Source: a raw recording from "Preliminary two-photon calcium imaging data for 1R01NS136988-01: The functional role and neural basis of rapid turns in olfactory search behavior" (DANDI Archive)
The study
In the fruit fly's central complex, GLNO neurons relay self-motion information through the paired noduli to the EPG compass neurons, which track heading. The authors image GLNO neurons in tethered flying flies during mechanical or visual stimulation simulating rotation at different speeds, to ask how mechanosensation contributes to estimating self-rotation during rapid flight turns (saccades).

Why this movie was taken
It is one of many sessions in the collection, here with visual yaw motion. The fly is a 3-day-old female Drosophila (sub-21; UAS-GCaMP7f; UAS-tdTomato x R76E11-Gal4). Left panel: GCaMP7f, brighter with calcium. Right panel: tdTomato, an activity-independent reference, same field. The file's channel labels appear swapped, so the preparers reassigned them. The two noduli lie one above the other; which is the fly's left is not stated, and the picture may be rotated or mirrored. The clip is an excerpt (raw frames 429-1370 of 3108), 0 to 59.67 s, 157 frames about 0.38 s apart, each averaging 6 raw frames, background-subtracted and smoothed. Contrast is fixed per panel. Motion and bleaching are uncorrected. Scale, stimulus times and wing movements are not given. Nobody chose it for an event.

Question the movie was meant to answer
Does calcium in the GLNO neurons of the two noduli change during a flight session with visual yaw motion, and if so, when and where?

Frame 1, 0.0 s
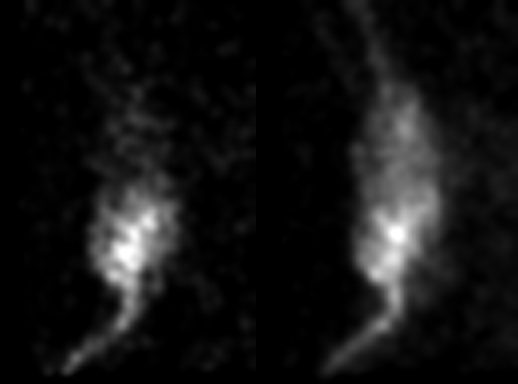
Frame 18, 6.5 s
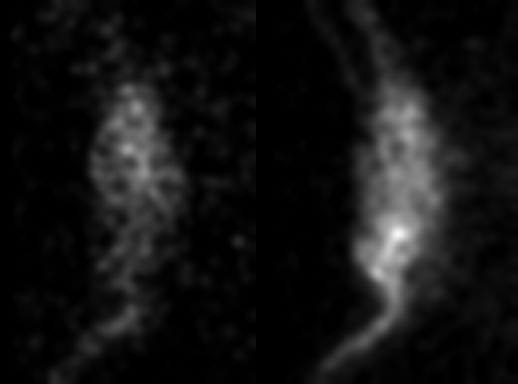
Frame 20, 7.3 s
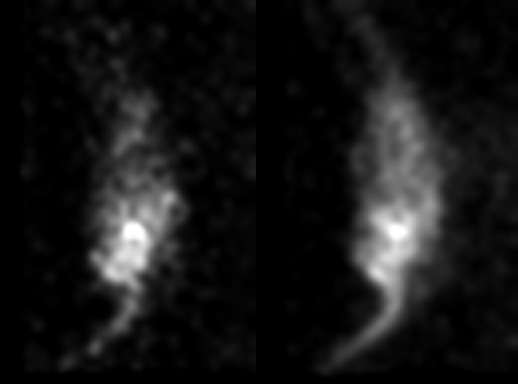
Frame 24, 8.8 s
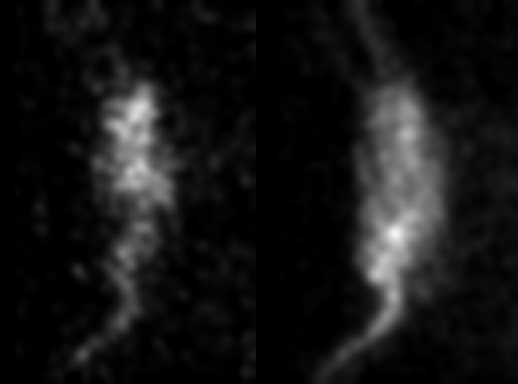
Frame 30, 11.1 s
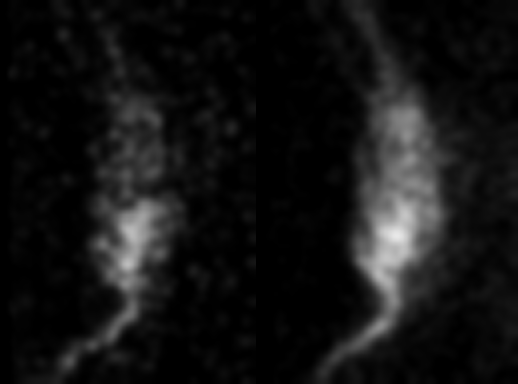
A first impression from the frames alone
The two noduli trade calcium in opposition, at irregular intervals and for very different durations. Seen: GCaMP7f moves between the lower arbor (0, 7.3, 13.4, 32.5, 43.6, 50.9 s) and the upper arbor (8.8, 23.0, 34.0, 42.5, 49.0, 55.5-59.7 s). Both tdTomato arbors stay visible and change far less. Phases range from about one frame to nearly 4 s, with no clear period. Established: PEN cells, which receive input in the noduli, carry opposite-signed turn signals on the two sides in walking flies. Inference: the GLNO difference between sides could be a signed yaw estimate or a turn command. An internally generated alternation would look the same here. The background asks whether calcium changes but does not describe this irregular flipping.

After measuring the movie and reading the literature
Left and right fly turn-input nerves alternate in flight
In tethered flying flies, calcium in nerve endings that feed the brain's compass tends to rise on one side as it falls on the other, strongly in five of six recordings and weakly in the sixth; whether visual motion, steering or an internal rhythm causes it could not be tested.

The test that would settle the cause, comparing the side difference with visual velocity and wingbeat, cannot be run: those traces are not in the files. What follows establishes the pattern, not its cause.

GLNO neurons end in the paired noduli and contact the PEN cells that shift the fly's compass. If they report turning, the two sides should move oppositely. In the main movie they do: the motion-corrected ratio gives r=-0.81, both halves agree, and circular-shift controls never go below -0.21. Each side swings three- to four-fold, and both are high together in 3% of frames against 19% expected. High bouts last 0.4-5.0 s. Six of six movies from five flies show the same sign, five strongly (-0.70 to -0.81) and one weakly (-0.36).

One control first looked bad. tdTomato weakly copies the alternation, and regressing GCaMP on it removes most of the opposition (main -0.23). The tdTomato fluctuation, however, is a pixel-by-pixel copy of the GCaMP fluctuation (map r 0.96) rather than the edge pattern movement would give. Bleed-through is the likely cause, so regressing on tdTomato erases real signal. In-plane movement simulated on a static image produces a side swing 36 times too small. Unratioed GCaMP gives -0.80. Averaging and background subtraction cannot create the opposition. Out-of-plane focus change and excerpt choice remain unchecked.

The main clip has no significant period (p=0.75). Two other visual sessions cycle at 12.4-12.7 s, and a third peaks non-significantly at 12.0 s. These three align on a common session clock (mean r 0.50; p=0.006; p=0.009, phase-randomised). This hints at a shared stimulus schedule, but is post hoc and covers three of five visual sessions. The main clip (about 15% explained) and movie 149 do not show it.

A signed yaw signal is the most likely account, inferred mainly from known circuitry. Vision and steering are about equally likely as the main driver in this clip, and an internal rhythm is possible.

The nearest known result, which I opened, is 'flip-flopping' of downstream PEN cells between the noduli in walking flies (PMC5440168). The connectome names GLNO as PEN input (PMC9477501). What is left as new is only the cell type and the flight setting, and the depositors designed their recordings around this left-right comparison. My search covered open papers only, and a recalled 2023 preprint could not be opened. I score it as a real, repeated, ordinary extension.

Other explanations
1. Mainly steering, efference or proprioceptive turn signal in the main movie. For: irregular 1-2 s bouts, weak period. Against: no behaviour to test it; timing apparently shared across three other flies' sessions. About 0.4.
2. Mainly visual stimulus of varied speed/direction. For: shared timing in 157/172/167. Against: weak period in main and 149; opposition also in the mechanosensory session 129, though its visual conditions are unknown. About 0.4.
3. Internally generated alternation independent of vision and movement. For: few co-active frames, irregular dwell. Against: shared timing; no direct evidence. About 0.15.
4. Movement, focus or bleed artefact producing the opposition. For: side index tracks shift; opposition lost after regressing on tdTomato. Against: motion simulation 36 times too small, tdTomato fluctuation is a map of GCaMP fluctuation, raw GCaMP alone -0.80. About 0.03. Unmeasured out-of-plane focus remains.
5. Normalisation or temporal averaging. Excluded: raw GCaMP -0.80; averaging control.

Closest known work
Nearest: PMC5440168 (Turner-Evans 2017, opened). P-EN neurons show 'an apparent flip-flopping of activity between the two noduli' with turns in walking flies in darkness; left-right difference vs angular velocity R=0.65, N=10 (Fig. 2C-D). Same: noduli, opposition, irregular flips. Different, and all that is left as new: GLNO inputs instead of P-EN, tethered flight instead of walking; here behaviour is not recorded.
PMC9477501 (Hulse 2021 connectome, opened): GLNO provide input to PEN; optic-flow input suggested for LNO types; cites Shiozaki 2020 for P-FN nodulus activity reflecting turning in flight. Anatomy; no GLNO recording in the passages read.
PMC10175609 (locust, opened): columnar neurons innervating the noduli are tuned to direction of simulated yaw. Other species and cells.
PMC7793622 (opened): LNa inputs directionally tuned to airflow. Other cell type and modality.
Lead only, not opened: Hulse et al. 2023 bioRxiv on visuomotor competition and the fly compass, recalled as treating GLNO; not found by search, a guessed id was not available.

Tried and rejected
- 'No clear period' as a dataset property: rejected; 2 of 6 movies (157, 172) have significant ~12.5 s cycles. It holds for the main clip.
- Main locked to mechanosensory session on the session clock: r -0.03.
- Lower nodulus leading upper: in main (-0.74 vs -0.56) but absent in 157 and inconsistent elsewhere.
- Regression on tdTomato as a movement control: invalid, since tdTomato carries GCaMP bleed-through.
- Cross-movie maxima over free lags (e.g. 0.84 at -37.8 s): not used.
- PMC5320684 opened by guess; unrelated.

